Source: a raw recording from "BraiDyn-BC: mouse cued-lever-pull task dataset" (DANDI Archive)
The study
Water-restricted, head-fixed mice were imaged across the dorsal cortex over 15 sessions while learning to pull a lever with the right forelimb within 1 s of a tone and hold it for a water drop. The collection links cortex-wide activity to movement and learning; this excerpt was not chosen for what it shows.

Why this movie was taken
It samples training day 4 (33 of 348 trials rewarded) in an awake male VGluT1-Cre::Ai162 mouse, 130 days old. GCaMP6s in excitatory neurons reports population calcium, not single cells, through the intact skull. Left panel: blue-excited fluorescence, fixed contrast. Right panel: blue minus violet dF/F against each pixel's 25th percentile in the clip, -8.9% (black) to +44.3% (white); some vessel signal may remain. Olfactory bulbs top, visual cortex bottom, left hemisphere left. 199 frames, 0 to 59.4 s, each averaging 9 raw frames (about 0.3 s); brief events are blurred. Scale not recorded. Tones (0.2 s) at 3.8, 8.4, 13.0, 17.8, 22.6, 27.4, 32.0, 36.6, 41.2, 49.1 s (all missed) and 55.5 s (pull too short). Lever pulls at 45.5, 51.4, 56.3 s; no licks or water. Load-sensor body movement was highest at 44-48 s.

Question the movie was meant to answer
How does activity across the dorsal cortex vary over time and between regions, and does it relate to tones, lever pulls or body movement?

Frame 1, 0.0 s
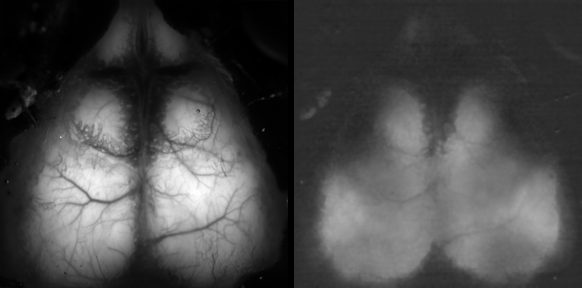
The excitatory neurons of both cortical hemispheres are already active above their low-activity baseline, almost 4 s before the first tone, so this state reflects ongoing activity rather than a cue response. Calcium enters these neurons when they fire and receive input, and GCaMP6s reports it as a pooled signal from cell bodies and neuropil. The signal outlasts spiking by hundreds of milliseconds.

The olfactory bulbs lie ahead of the frontal motor areas, followed by somatosensory cortex, midline retrosplenial cortex and posterior visual cortex, with auditory and temporal areas along the side. Branching vessels stand out in the raw fluorescence because hemoglobin absorbs the light.

The dF/F is strongest in a medial frontal patch, probably secondary motor cortex, and in a posterolateral band, probably lateral somatosensory to auditory or temporal association cortex. Central somatosensory cortex is weaker, and the bulbs stay near baseline. The near mirror symmetry fits callosal coupling and shared thalamic or neuromodulatory drive, though one frame cannot separate these, and bleaching or residual blood signal may add to the level.

In a trained mouse, a tone should recruit auditory cortex and then the left forelimb motor areas that drive the right paw. The recording tests whether such coupling exists on day 4, when most tones are still missed.

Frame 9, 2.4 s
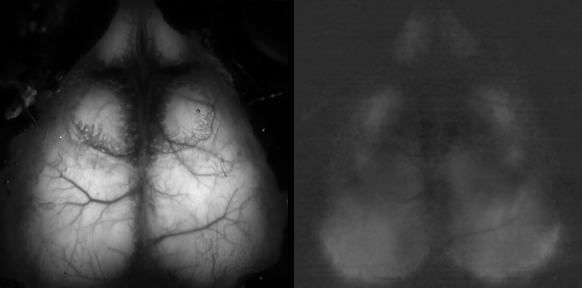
Cortical excitatory neurons pass through a spontaneous wave of activity and then quieten, all before the first tone and without a lever pull. The medial frontal and posterolateral populations are strongest at about 0.3 s. Activity then spreads across visual, parietal and retrosplenial cortex in both hemispheres, peaking near 1.2 s as the frontal patches weaken. More than half of this signal is gone by 2.1 s, and visual cortex falls last, still at about 19% then and 10% by 2.4 s. This decline is compatible with reduced firing plus slow GCaMP6s decay, and too fast for the bleaching raised earlier as a possible contributor.

As the posterior cortex declines, a different pair of patches becomes active in anterolateral frontal cortex, probably lateral motor areas, with a weaker strip behind them in lateral somatosensory cortex. The olfactory bulbs also rise slightly. Other awake-mouse recordings show similar alternation between posterior-medial and anterolateral networks. Here it could reflect an arousal shift or small orofacial movements such as whisking or sniffing, but the frames cannot distinguish these.

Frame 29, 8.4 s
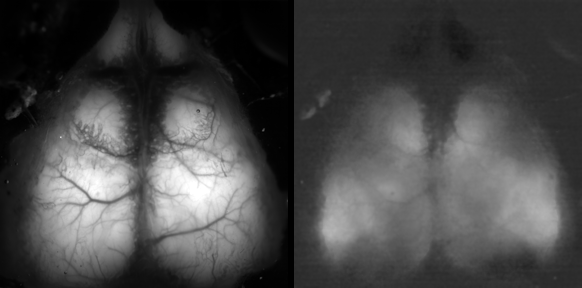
Excitatory neurons fall to a low level across most of the dorsal cortex around the first tone, then rebuild the opening coactivation pattern in steps. Just after the 3.8 s tone a weak rise of about 4% spans most of the cortex instead of picking out auditory areas, and by 4.5 s only the anterolateral frontal patches, already active before the tone, stand out. Paired posterolateral foci, probably auditory or temporal association cortex, appear with faint medial frontal partners at 4.8 to 5.1 s, about 1 s after the tone and so late for a direct sensory response. Lateral somatosensory cortex rises weakly on both sides at 5.4 s and subsides.

The posterolateral foci return by 6.3 s. They and medial frontal cortex strengthen sharply at 7.5 s while visual cortex drops to as much as 9% below baseline, then activity spreads through parietal and medial cortex by 8.4 s, with the far posterior cortex lagging. The sharp rise comes about 0.9 s before the second tone, so that tone cannot have triggered it.

This recurrence suggests a preferred internal network state, perhaps a default-mode-like one, joined by long-range corticocortical connections. The visual dip may be reduced input or local inhibition, but residual blood signal could deepen it.

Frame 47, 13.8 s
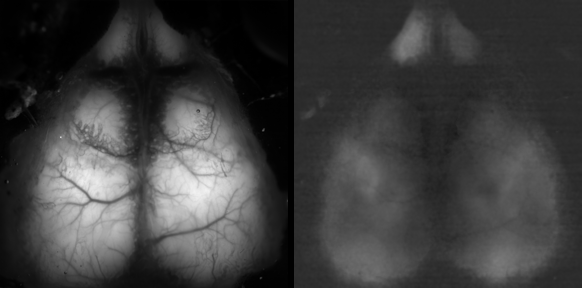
Excitatory neurons repeat the frontal-posterolateral cycle, then leave it as the olfactory bulbs become active. The coactive state weakens by 9.3 s, mostly in posterolateral and visual cortex while frontal cortex keeps about half its signal, with no clear auditory response 0.9 s after the second missed tone. Without another tone, activity rebuilds across cortex by 10.2 s, and medial frontal, parietal and posterolateral populations strengthen by 11.1 s while lateral visual cortex is again weaker. At 12.0 s activity shifts toward retrosplenial and left visual cortex, which supports a recurring posterior lag.

At 12.9 s, around the third tone at 13.0 s, medial parietal and retrosplenial cortex quieten while posterolateral cortex rises to 22-24%. An auditory contribution is possible, though these sites had reached that level without a tone. At 13.8 s the bulbs are prominent, more so on the left, while cortex keeps only weak lateral somatosensory and posterior visual activity. The left bulb was already rising at 12.3 to 12.6 s, so the tone did not start it. Bulb VGluT1 neurons are mainly mitral and tufted cells, whose activity in awake mice follows sniff timing (PMC3610170). A sniffing bout is therefore plausible, and load-sensor movement rises slightly at 12-14 s, from 0.2 to 0.5 of the session average.

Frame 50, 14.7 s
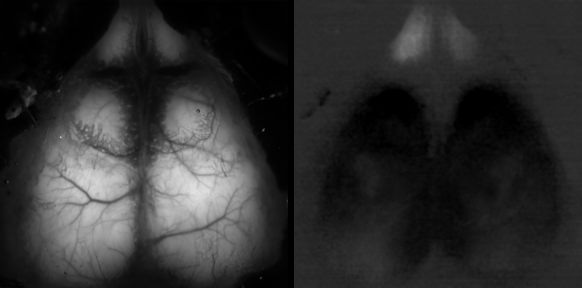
Excitatory neurons across nearly the whole dorsal cortex become quiet together while the olfactory bulbs stay active, stronger on the left. The decline is ordered: medial frontal cortex is at baseline by 14.1 s, and frontal motor areas and medial parietal-retrosplenial cortex fall below baseline by 14.4 s. Lateral somatosensory and posterior visual populations hold out longest, leaving only faint traces by 14.7 s. The persistent bulb signal argues against a general dimming of the recording.

The drop probably reflects withdrawal of shared excitatory or neuromodulatory drive, or stronger local inhibition, with calcium then cleared from the neurons. Baseline here is each pixel's 25th percentile, so dipping below it means unusually low signal, not necessarily zero firing. Increased blood volume after the preceding activity could deepen it if incompletely corrected.

The bulbs are therefore at least partly decoupled from dorsal cortex, still compatible with odour input or sniffing. The missed 13.0 s tone is not a good explanation for the fall: retrosplenial activity was already declining before it, and a similar collapse occurred before the first tone.

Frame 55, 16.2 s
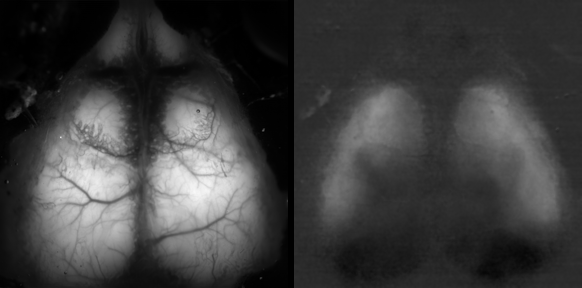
Excitatory neurons leave the cortex-wide quiet state from the front and sides, while the olfactory bulbs return to baseline. Suppression is broadest at 15.0 s, once the remaining visual signal has gone. Frontal populations lead the recovery at 15.3 s, and anterolateral frontal and posterolateral cortex rise above baseline by 15.6 s. This burst partly collapses at 15.9 s. By 16.2 s a stronger one fills the frontal motor areas and joins them to auditory-temporal cortex through a lateral somatosensory strip. Central somatosensory and medial parietal cortex stay weak, and visual cortex remains below baseline.

The two-step return suggests bursts of shared excitatory drive, probably callosal, corticocortical or thalamic, rather than one smooth recovery. Anterolateral frontal signal halves within 0.3 s at 15.9 s, which is fast for GCaMP6s decay alone, so imperfect blood correction may contribute; the brain itself barely moves. No tone or lever pull occurs here, so the rebound is not triggered by a new cue. The bulbs fade as cortex recovers, which fits a sniffing bout ending but does not show that one controls the other.

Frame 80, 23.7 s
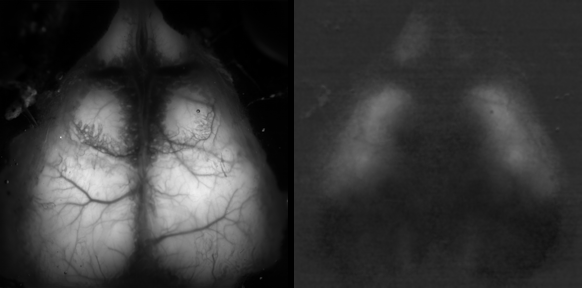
Excitatory populations run through the medial-posterior network state again, then switch to the anterolateral one. Retrosplenial and posterolateral cortex are active at 16.8 s, and activity has contracted to anterolateral frontal and lateral somatosensory cortex by 17.4 s. By 18.6 s, 0.8 s after the missed tone, medial frontal and posterolateral cortex are coactive, with weaker visual cortex. The tone could have contributed, but the same pattern arose earlier without one.

At 19.8 s the symmetry breaks: somatosensory, parietal and visual cortex are more active on the right than on the left, so the hemispheres are not locked together. Left-sided limb or whisker input is one possible cause, though the load sensor stays low. Both sides are broadly active at 21.3 s, sparing a central patch, probably somatosensory.

Anterolateral frontal cortex is below baseline from 21.6 to 22.5 s, while posterior visual activity persists. At 22.8 s, 0.2 s after the next missed tone, it jumps to 9% with weaker lateral and posterolateral activity. This may include a response to the tone, but similar frontal rises occurred without one. At 23.7 s the anterolateral strips are active beside a silent medial and visual cortex. The left bulb is weakly active, weakening the earlier suggestion that bulb activity ends as cortex recovers.

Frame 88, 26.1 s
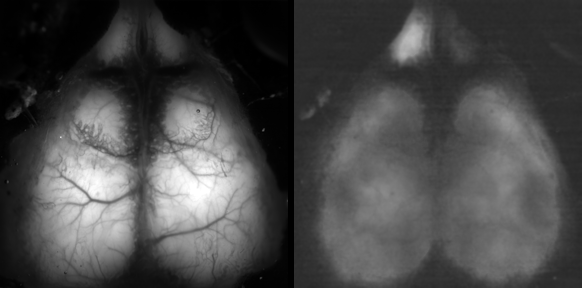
Excitatory neurons switch from the anterolateral network to a cortex-wide active state, and the left olfactory bulb joins in. The anterolateral strips fade by 24.0 s and fall below baseline by 24.3 s, then central somatosensory-parietal cortex begins to rise at 24.6 s, more clearly on the left. By 25.2 s activity has broadened into frontal and posterolateral cortex, and by 25.8 s it fills both hemispheres, including visual cortex. It persists at 26.1 s, with the left bulb strongest of all at about 29%.

This begins about 2 s after the missed 22.6 s tone and ends before the next, with no lever pull, so a cue response is unlikely. The load sensor rises with it, from 0.3 to 0.9-1.2 of the session average at 24-28 s, so an uninstructed body movement with sniffing and raised arousal is the likeliest cause. Shared neuromodulatory or thalamic drive could recruit so many areas. Unequal nostril airflow could explain the bulb asymmetry. Bulb and cortex rising together shows that their earlier decoupling is not fixed.

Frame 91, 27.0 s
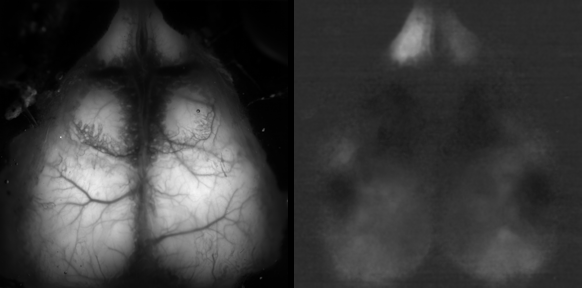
Excitatory neurons leave the cortex-wide active state from front to back, while the olfactory bulbs stay active. Frontal motor populations weaken most by 26.4 s, while parietal and visual cortex hold much of their signal. By 26.7 s frontal cortex is near or below baseline, as are paired posterolateral patches, the same sites that were foci before and probably auditory or temporal association cortex; they were already the weakest part of the lateral cortex. At 27.0 s both are further suppressed, leaving a small left lateral somatosensory focus and residual visual activity, strongest on the right.

This repeats the earlier frontal-first, visual-last order and is under way before the 27.4 s tone, so withdrawal of shared internal drive, or local inhibition, is likelier than a cue effect. The load sensor is still raised at 26-28 s, so the frontal and posterolateral decline comes during a movement period and not after it. The drop within 0.6 s is fast for GCaMP6s, and incompletely corrected blood signal may steepen it. The persistent, left-dominant bulb signal shows bulb and cortex separating again.

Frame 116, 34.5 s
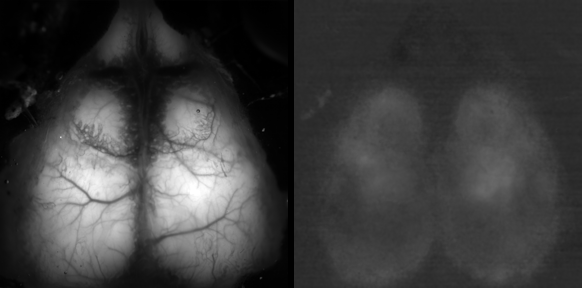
Excitatory neurons finish their collapse, rebuild the medial frontal-posterolateral network, then shift activity toward somatosensory cortex. At 28.2 s, 0.8 s after the missed tone, frontal, lateral and posterolateral cortex are far below baseline and parietal and visual cortex are near it, while the bulbs are still active but falling. The decline began before that tone, though blood signal may exaggerate its depth. Cortex is most suppressed at 28.5 s, rebounds abruptly and broadly at 29.1 s with no tone or pull, and weakens again as the bulbs fall quiet.

Medial frontal and posterolateral populations are coactive by 30.6 s, with lateral somatosensory and visual cortex below baseline. By 31.8 s, mostly before the 32.0 s tone, posterolateral cortex reaches 17-18% and parietal and retrosplenial cortex have joined; visual cortex follows by 32.1 s. At 33.3 s posterior medial cortex has faded but the frontal and posterolateral patches persist, so frontal-first collapse is not a fixed rule. The posterolateral focus is now twice as strong on the right. It may include an auditory contribution, but its network was active beforehand.

By 34.5 s central somatosensory-parietal cortex is active, more strongly on the right, perhaps from left-body sensation or movement; no lever pull occurred.

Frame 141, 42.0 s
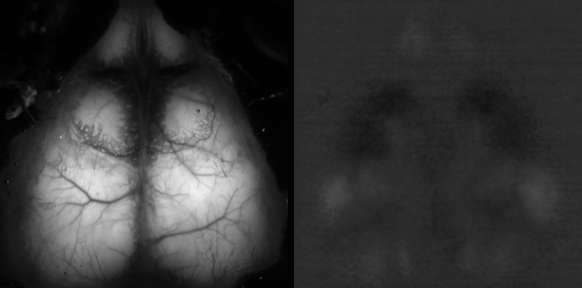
Excitatory neurons pass through another broad active state, then repeat the frontal-posterolateral to posterior sequence, ending with frontal motor cortex suppressed. By 35.7 s most of both hemispheres is active, with central somatosensory-parietal cortex weaker on the left. Activity remains broad at 36.9 s, 0.3 s after a missed tone, so that tone did not start it, then collapses within 0.6 s. Load-sensor movement stays near 0.2-0.3 of its average, so a broad active state does not require much body movement.

By 38.4 s visual and parietal cortex are suppressed, while paired posterolateral foci and faint anterolateral strips persist. Medial and anterolateral frontal and posterolateral populations are coactive at 39.6 s. Retrosplenial cortex joins by 39.9 s, and parietal and visual cortex with left somatosensory cortex carry what remains by 40.8 s, before the next tone.

After the 41.2 s tone the posterolateral foci rise on both sides, from 3-4% at 41.1 s to 12-14% at 41.7 s, while the cortical average gains little overall. At 42.0 s they are shrinking beside suppressed anterolateral frontal cortex. This timing and place make an auditory response plausible, but visual and retrosplenial cortex also rise at first and similar foci arose earlier without a tone. Low frontal motor activity fits the missed response, without proving a failed sensory-to-motor link.

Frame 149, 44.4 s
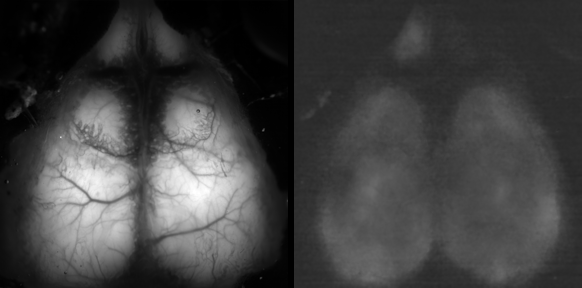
Excitatory neurons drop out of the post-tone pattern, rebuild the medial frontal-posterolateral network, then become broadly active as the mouse enters its period of greatest body movement. At 42.3 s, 1.1 s after the missed tone, most of dorsal cortex is suppressed and the posterolateral foci have nearly gone. By 42.9 s frontal, retrosplenial and visual populations are recovering, while somatosensory-parietal cortex stays low, most deeply on the right. Medial frontal, posterolateral and retrosplenial populations are strongly coactive by 43.2 s, this time with visual cortex rather than before it, so the posterior lag is not fixed. At 43.8 s frontal and posterolateral patches stand out again, stronger in the right posterolateral cortex.

By 44.4 s this pattern has given way to more even activity, with a somatosensory-parietal focus, stronger on the left, and a left bulb that is beginning to rise. Rising arousal, sniffing and limb or trunk feedback could together produce this. It precedes the 45.5 s pull by about 1 s, so preparation is possible, but the breadth favours a general movement state.

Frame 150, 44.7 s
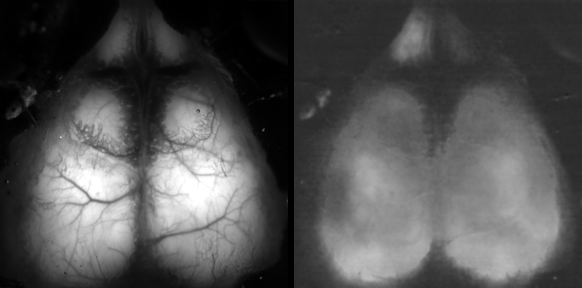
Excitatory neurons across both hemispheres ramp up together within 0.3 s as the mouse enters its strongest body movement, about 0.8 s before the 45.5 s lever pull. The somatosensory-parietal foci enlarge on both sides, probably including limb, trunk and perhaps whisker areas, and posterior visual cortex becomes at least as active. Frontal motor cortex rises less, so the pattern looks more like a movement and arousal state than a focal left forelimb motor command. In other awake mice, locomotion and arousal similarly recruit visual and somatosensory cortex through neuromodulatory and thalamic input, and feedback from the moving body could add to it here.

The left posterolateral site, probably auditory or temporal association cortex, reaches only about half the level of its right partner, so the drive is not uniform. The left olfactory bulb strengthens and the right joins weakly, compatible with sniffing. Faint vessel outlines in the dF/F point to some uncorrected blood signal or slight brain shift, but the shift is far too small to produce a cortex-wide rise of about 11%.

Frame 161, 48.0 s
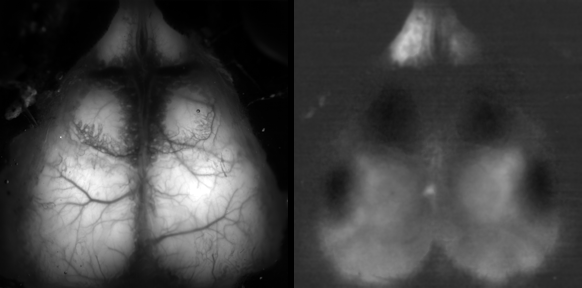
Excitatory neurons of somatosensory-parietal cortex reach their strongest activity in both hemispheres around the 45.5 s lever pull, then sustain a weaker posterior state through the high-movement period. The signal is already intense at 45.3 s and spreads over a larger area on the right, where it exceeds the displayed range, so its true peak is unknown. A right-paw command or its feedback should favour the left, so bilateral limb and trunk movement, with its sensory feedback, is a better explanation than the pull alone.

Frontal motor populations weaken by 46.2 s and are below baseline by 48.0 s. The paired posterolateral sites, probably auditory or temporal association cortex, also dip below baseline from about 47.1 s, the left first. Movement can suppress auditory cortex through motor input to inhibitory neurons, although other studies find raised ongoing activity there (PMC10499203), so this is only one possible cause. Delayed blood-volume changes may deepen these dips, and the midline spot is probably vascular.

Visual cortex stays moderately active and both bulbs persist, left-dominant, compatible with continued arousal and sniffing. The frontal and posterolateral dips begin while load-sensor movement is still high, so they are not simply a rest state.

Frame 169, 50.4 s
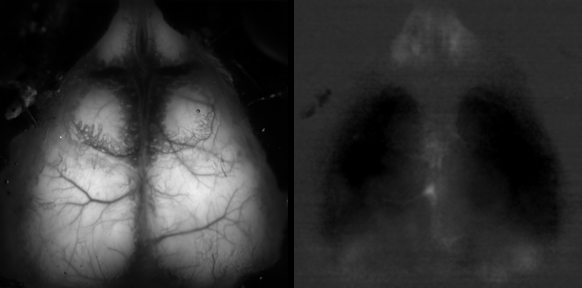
Excitatory neurons lose the movement-associated posterior state as the high-movement period ends, then frontal and lateral cortex fall deeply quiet. Somatosensory-parietal activity fades first, largely gone by 48.9 s, while visual cortex holds on. This order fits loss of limb and trunk feedback before the slower decline of arousal.

Anterolateral frontal populations are already recovering from their 48.3 to 48.6 s low by 48.9 s, before the 49.1 s tone, so their continued climb to 8-9% at 49.8 s cannot be credited to the cue alone. The left posterolateral focus, probably auditory or temporal cortex, rises from below baseline to 5-6% at 49.5 to 49.8 s with little change on the right, so a small auditory contribution is possible. Both rises then fail. By 50.4 s frontal motor and lateral somatosensory cortex are far below baseline on both sides, about 1 s before the next pull, so no sustained motor preparation is evident.

Withdrawn shared drive or inhibition is likely, with delayed blood-volume increase perhaps deepening the dip. The bulbs fade and become more symmetric, compatible with sniffing subsiding. The midline spot persists and joins a thin vessel, strengthening its vascular interpretation.

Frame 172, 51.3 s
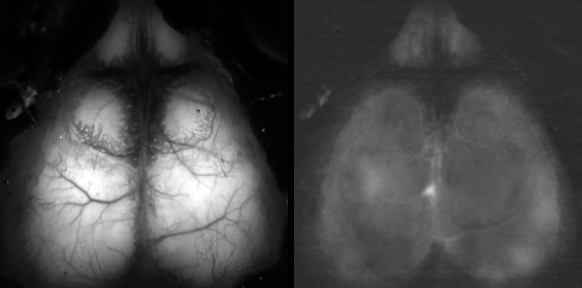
Excitatory neurons across both hemispheres leave the deep quiet state and become broadly active around the lever pull at 51.4 s. Suppression is deepest at 50.7 s. By 51.0 s, before the pull, the anterolateral frontal margin, medial cortex and right visual cortex have recovered first while lateral somatosensory cortex lags, and by 51.3 s nearly all dorsal cortex is above baseline.

The strongest cortical focus is now in left somatosensory cortex, at about 18% against 10% at the matching place on the right. This is the side expected for right-forelimb movement or its feedback, unlike the bilateral pattern at the first pull, but its position could also fit whisker cortex. Right posterolateral and visual populations are active too, so a wider movement or arousal state is likely. Medial and frontal recovery thus precedes the pull, but the 0.3 s averaging cannot separate preparation from execution for the somatosensory focus.

The pull comes 2.3 s after the missed tone, too late to be rewarded and probably self-initiated. Vessel outlines suggest residual blood signal and a slight brain shift, but these are too small and too symmetric to explain the one-sided focus.

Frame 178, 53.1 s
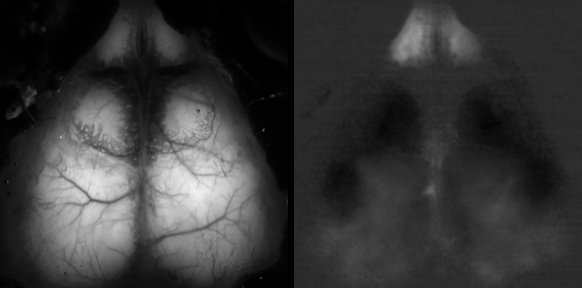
Excitatory neurons of left somatosensory cortex intensify just after the 51.4 s pull and then share activity with the right, before frontal and lateral cortex fall quiet. The left focus enlarges backward toward parietal cortex by 51.6 s and stays strong at 51.9 s, peaking near 25%, while a weaker right partner of about 16% grows later. The left lead fits right-forelimb movement and its sensory feedback, and the later bilateral spread suggests wider limb or trunk involvement or callosal input.

Frontal motor populations weaken from 51.9 s and fall to or below baseline by 52.5 s, as the paired posterolateral patches, probably auditory or temporal association cortex, also darken. By 53.1 s these areas are about 4% below baseline, somatosensory activity is nearly gone and weak visual activity remains. This resembles the sequence after the first pull. Load-sensor movement rises from 0.9 at 50-52 s to 1.6 of the session average at 52-54 s, so the dip comes during continued movement, perhaps through local inhibition or withdrawn drive, deepened by blood volume. The bulbs strengthen meanwhile, left-dominant, compatible with renewed sniffing.

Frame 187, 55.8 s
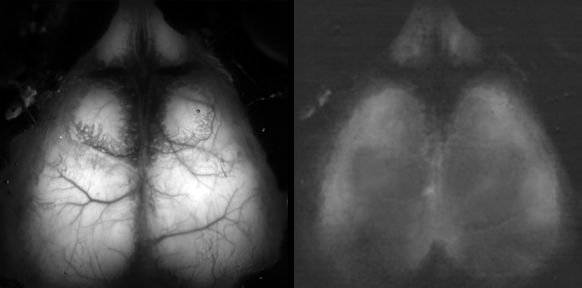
Excitatory neurons leave a deep quiet state and become active along the frontal and lateral cortex around the 55.5 s tone, before the 56.3 s pull. Anterolateral frontal populations activate briefly at 54.0 s while lateral somatosensory cortex is near its lowest, then fall below baseline by 54.6 s; weak central somatosensory-parietal foci appear at 54.3 s. Frontal cortex recovers partly by 54.9 s, but there is no further build-up by 55.2 s.

As the tone sounds, anterolateral frontal cortex jumps from 3% to 15% within 0.3 s, while the posterolateral auditory-temporal sites are still near baseline. At 55.8 s, 0.3 s after tone onset, those sites reach 16-18% and a lateral strip joins them to both frontal motor areas, with central somatosensory and visual cortex weaker. This is a strong candidate for tone-linked recruitment, since the sharp rise spans the cue and precedes a pull 0.8 s after it. However, frontal cortex rises first, the opposite of a simple auditory-to-motor relay, the activity is bilateral, and a similar pattern arose without a tone at 16.2 s. The bulbs fade and lose their left dominance, so sniffing probably subsides, as load-sensor movement falls to 0.2.

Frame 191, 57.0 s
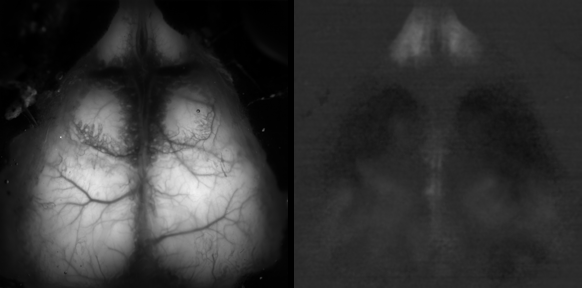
Excitatory neurons shift their activity from frontal motor to somatosensory-parietal cortex around the 56.3 s pull, then frontal and lateral cortex fall quiet. The frontal populations already weaken by 56.1 s, as a compact right somatosensory focus emerges with a more diffuse left partner. Both foci are clear by 56.4 s and outlast the frontal signal at 56.7 s, but are nearly gone by 57.0 s. Their onset around or just before the pull allows preparation, early limb movement or sensory feedback, and 0.3 s averaging cannot separate these.

The lack of a left lead weakens its value as a signature of right-forelimb pulling. Right posterolateral cortex stays strong through 56.4 s, where a tone contribution remains possible.

Somatosensory activity followed by frontal suppression has now accompanied all three pulls, perhaps through local inhibition or withdrawn drive, with blood volume deepening the dip. The dip is shallow here, 1-4% below baseline, and begins 0.4 s after the pull against roughly 1 to 2 s for the earlier ones, so it is not tightly locked to pulling. Similar frontal collapses also occurred without pulls. The bulbs strengthen meanwhile, compatible with renewed sniffing.

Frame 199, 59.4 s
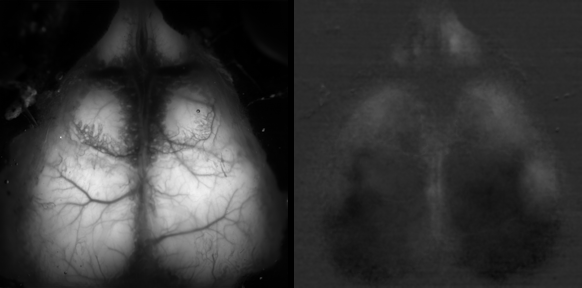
Excitatory neurons rebound weakly across both hemispheres after the pull, then settle into the anterolateral network with posterior cortex suppressed. At 57.3 to 57.6 s somatosensory, parietal, retrosplenial and visual cortex rise, with an oblique left somatosensory band strongest. By 57.9 s anterolateral frontal strips join that band. At 58.5 s the strips are gone and medial frontal cortex is suppressed, but the left band persists. The strips return by 59.1 s as parietal and visual cortex fall below baseline, and at 59.4 s a right lateral focus, probably lateral somatosensory or auditory cortex, remains without an equal left partner.

No tone or pull occurs here, so a left somatosensory lead is not pull-specific; smaller right-limb or whisker movements could drive it. The frontal flicker of about 10% is fast for GCaMP6s, but the brain barely moves, so it is probably neural with some residual blood signal.

The left bulb drops while the right stays active, so left dominance is not fixed. Over the minute, the clearest body-movement link is in the left bulb and, during the strongest movement, in somatosensory and visual cortex. Much of the other activity varies without tones or pulls, fitting a mouse that is not acting on the cue, whether through incomplete learning or low engagement.

